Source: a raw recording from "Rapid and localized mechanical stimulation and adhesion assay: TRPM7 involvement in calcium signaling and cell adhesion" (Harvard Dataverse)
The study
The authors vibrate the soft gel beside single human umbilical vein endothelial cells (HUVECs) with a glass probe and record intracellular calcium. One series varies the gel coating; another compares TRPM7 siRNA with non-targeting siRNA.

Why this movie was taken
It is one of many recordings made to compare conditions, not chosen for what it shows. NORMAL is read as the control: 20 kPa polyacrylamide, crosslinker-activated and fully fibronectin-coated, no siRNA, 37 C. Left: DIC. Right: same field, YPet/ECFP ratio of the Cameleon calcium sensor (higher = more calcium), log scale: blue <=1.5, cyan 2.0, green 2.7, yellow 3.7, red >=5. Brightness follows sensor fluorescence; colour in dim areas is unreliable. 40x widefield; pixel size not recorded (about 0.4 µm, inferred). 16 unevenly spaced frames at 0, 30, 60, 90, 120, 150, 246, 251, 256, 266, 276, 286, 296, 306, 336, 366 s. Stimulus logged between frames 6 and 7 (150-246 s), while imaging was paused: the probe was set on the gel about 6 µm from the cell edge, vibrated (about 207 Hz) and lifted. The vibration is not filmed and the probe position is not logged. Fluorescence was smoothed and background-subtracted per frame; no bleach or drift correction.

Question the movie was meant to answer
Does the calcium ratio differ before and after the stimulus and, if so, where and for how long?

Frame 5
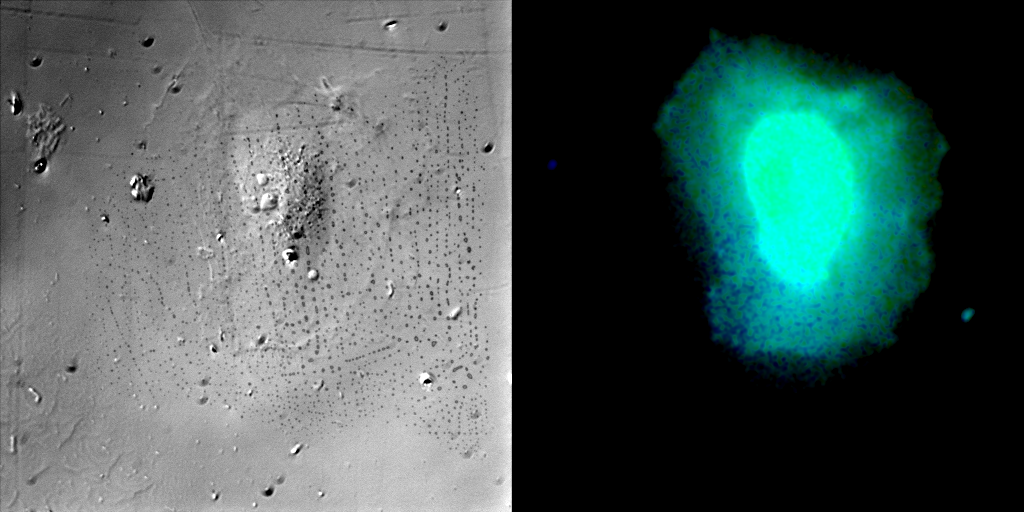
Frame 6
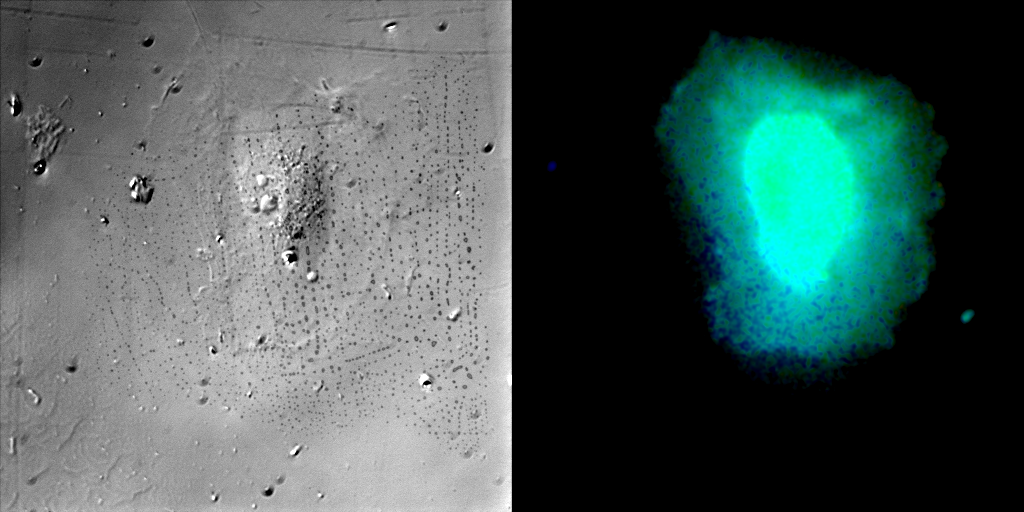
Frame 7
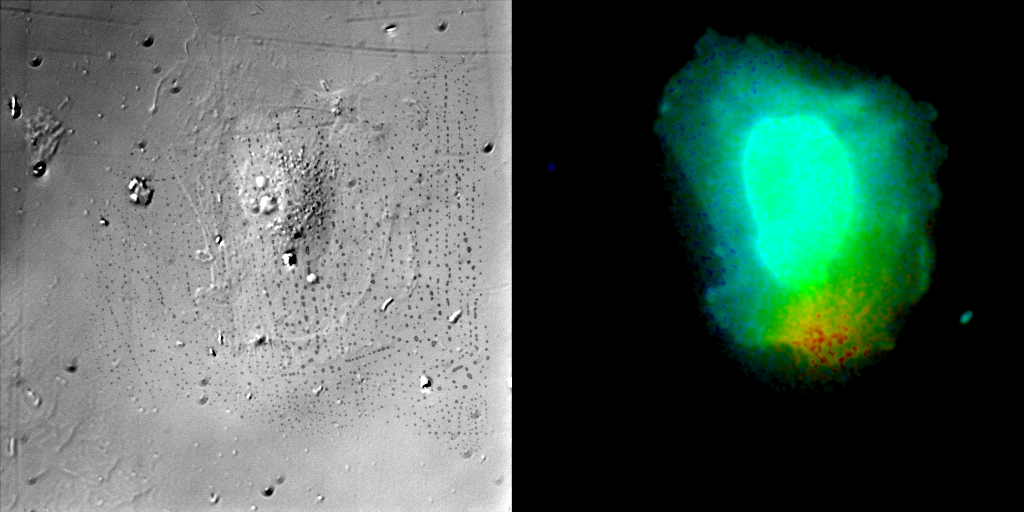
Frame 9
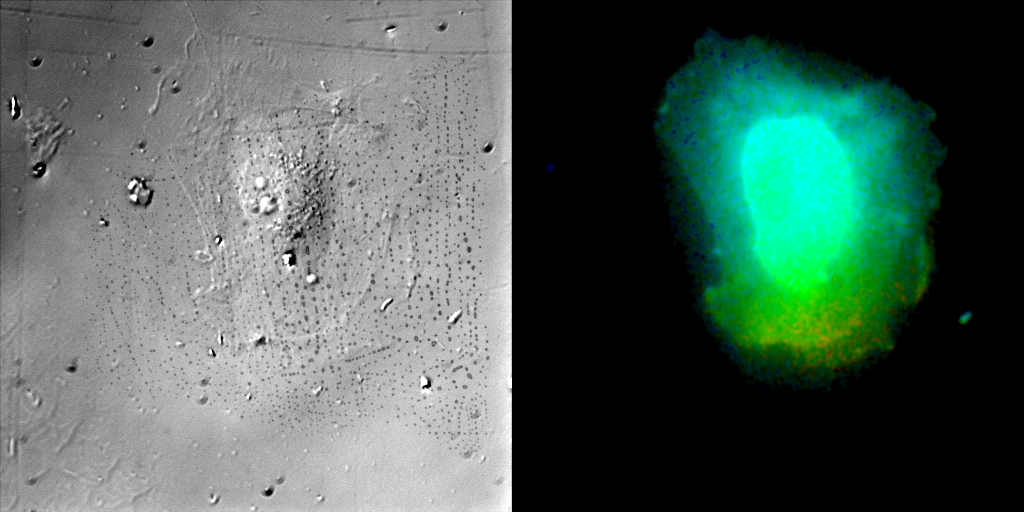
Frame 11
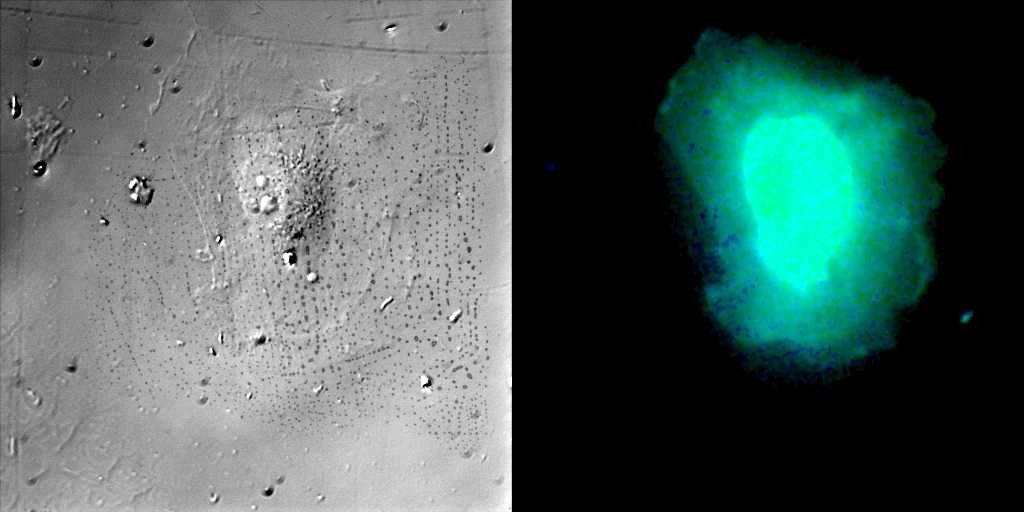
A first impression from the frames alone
Strong calcium rise stays confined to one end and does not regenerate across the cell. Seen: after the pause the ratio is about 3.5 to 4 at one margin, against about 2 before. It grades down into the cell body, and most of the cell body and the far lamella stay near 2. About 85% of the rise is gone within 20 s of the first post-stimulus frame. Known: in an earlier study of vibrated HUVECs most control responses were global, and emptying stores or blocking PLC made them mostly local [PMC3203865]. Inference: this cell may have had entry with little IP3-driven amplification, because of low IP3, poorly filled stores or a sub-threshold stimulus. A fading remnant of a global response is less likely, because the zone was still widening at frame 8, but the gap cannot exclude it.

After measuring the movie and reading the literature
Local calcium rise is this assay's usual response
When the soft gel beside this blood-vessel cell was shaken, calcium rose at one end only and was nearly back to normal about 30 seconds after imaging resumed, a pattern the source paper calls typical.

What cannot be tested comes first. The stimulus was not filmed, the probe position was not logged and no drug was used, so neither the cause of the confinement nor the calcium source can be decided here.

The observation itself is confirmed in one cell. After the pause the hotspot ratio is about 4 against 2.0 before. The lower third rises 38% at 246 s and 58% at 251 s; the far third stays within 2% through 266 s. About 86% of the hotspot rise is gone by 266 s and the lower third is 3% up at 276 s. Bright pixels alone give the same result (57%), drift is at most 0.2 px and almost no pixels reach the red limit. Smoothing and widefield blur may soften the gradient but could not produce a one-ended transient.

It is also ordinary. Among fully coated cells 3 of 4 are local (far/near 0.01, -0.03, 0.01) and 1 of 4 is global (0.93), so the measurement can see both. A low-fibronectin cell rises weakly and locally; an uncoated one shows no local rise. Four cells are too few to call local 'usual'; that rests on the source paper, PMC4422584, which says the response is 'in most cases' a transient rise near the probe tip and calls this typical in its Fig 3 caption. Nothing new is left beyond measured values for the far end.

The first reader's expectation came from PMC3203865, with 80% global controls but a different, horizontally vibrating, inserted probe. A sub-threshold or more focused stimulus, which the reader also listed, is my leaning, but it is untested. Against it, reported strain was not lower, and one like-treated cell went global. Low IP3 or unfilled stores remains possible but is not singled out, since gadolinium and ML-7 also leave mainly local responses.

A remnant of a global response is unlikely but not excluded. Against my reading, the global cell recovers top first and by 305 s looks local (2/7/16%). But that came 69 s after imaging resumed, with total excess falling throughout, whereas here it grew 54% in the first 5 s. The 96 s gap keeps about 7% for this rival.

Why one cell goes global and three stay local is open. Baseline ratio does not separate them, but a single global cell is no test, and the distinction was published in 2011. Verdict: confirmed, already in the source paper, low interest.

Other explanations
1. Remnant of a global response, about 7%. For: the 96 s before frame 7 are unfilmed. The one global cell does pass through a bottom-weighted stage: 16/24/29% at 285 s and 2/7/16% at 305 s, top/bottom 0.15, which would score as local. Against: in that cell the stage came 49-69 s after imaging resumed, with total excess falling in every frame and a bottom rise of only 16%. Here the first frames show 38 then 58%, excess growing 54% in 5 s and a flat far third. Imaging resumed immediately after trigger and lift.
2. Low IP3, PLC or store amplification (reader's idea), about 20% as the reason. For: thapsigargin and U73122 make responses mostly local. Against its specificity: so do gadolinium and ML-7. Untested here.
3. Weaker or more focused stimulus than in 2011, or a sub-threshold one, about 45% as the reason. For: vertical vibration, tip of about 35 um barely touching the gel, against horizontal, about 50 um, inserted 25 um deep. Against: peak strain reported as similar or slightly high for both designs; the 2011 probe was farther from the cell (13 against 6 um); one like-treated cell went global. Untested.
4. Membrane wounding, about 4%. Against: return to baseline and no leftover hotspot. In other3 the hotspot is still raised 121 s after imaging resumed (2.63 against about 2.2), so it is not excluded there. Untested.
5. Imaging artefact, <1%. Per-frame background subtraction and smoothing could bias dim edges, but bright pixels alone give 57%, drift is <=0.2 px and the far third is flat. Widefield blur and smoothing can soften the gradient but not create a twofold one-ended transient.

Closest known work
Nearest: PMC4422584 (source, opened): same cells, gel, sensor and stimulus; local rise near the probe reported as typical. Differs only in quantifying one region. Nothing is left as new beyond numbers for the far end of this cell.
PMC3203865 (2011, opened): same sensor and cell type, horizontal vibration, inserted probe; 80% of controls global, 20% local, the Fig 2B caption describing this form; drugs as above.
PMC4337650 (opened, passages): human mesenchymal stem cells, laser-tweezer force; separates calcium entry from ER release and involves TRPM7. Different cell and stimulus; it reports no ER oscillations in bovine aortic endothelial cells under that force in calcium-free conditions.
PMC6692577 (opened, abstract and introduction): endothelial TRPV4 entry amplified by IP3-receptor release into waves; chemical agonist, intact arteries.

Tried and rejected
- Drift, repeated frames, display limit, dim-edge colour, choice of mean or median: none accounts for the rise.
- Faded global response: disfavoured because excess was rising at resumption. My earlier statement that the global cell's ends fall nearly together was too strong: the top recovers first, to 6/11/19% at 295 s.
- My earlier 'no pixels' at the red limit is corrected to at most 0.011%.
- Baseline ratio as predictor: bottom-third 2.03, 2.28, 1.89 (local) against 1.95 (global); one global cell, so no test.
- Literature: four searches gave nothing closer than this group's two papers.
- Not run: diffusion model (ratio nonlinear in calcium, scale clipped in other cells). Not possible: siRNA movies, drugs, filmed stimulus.

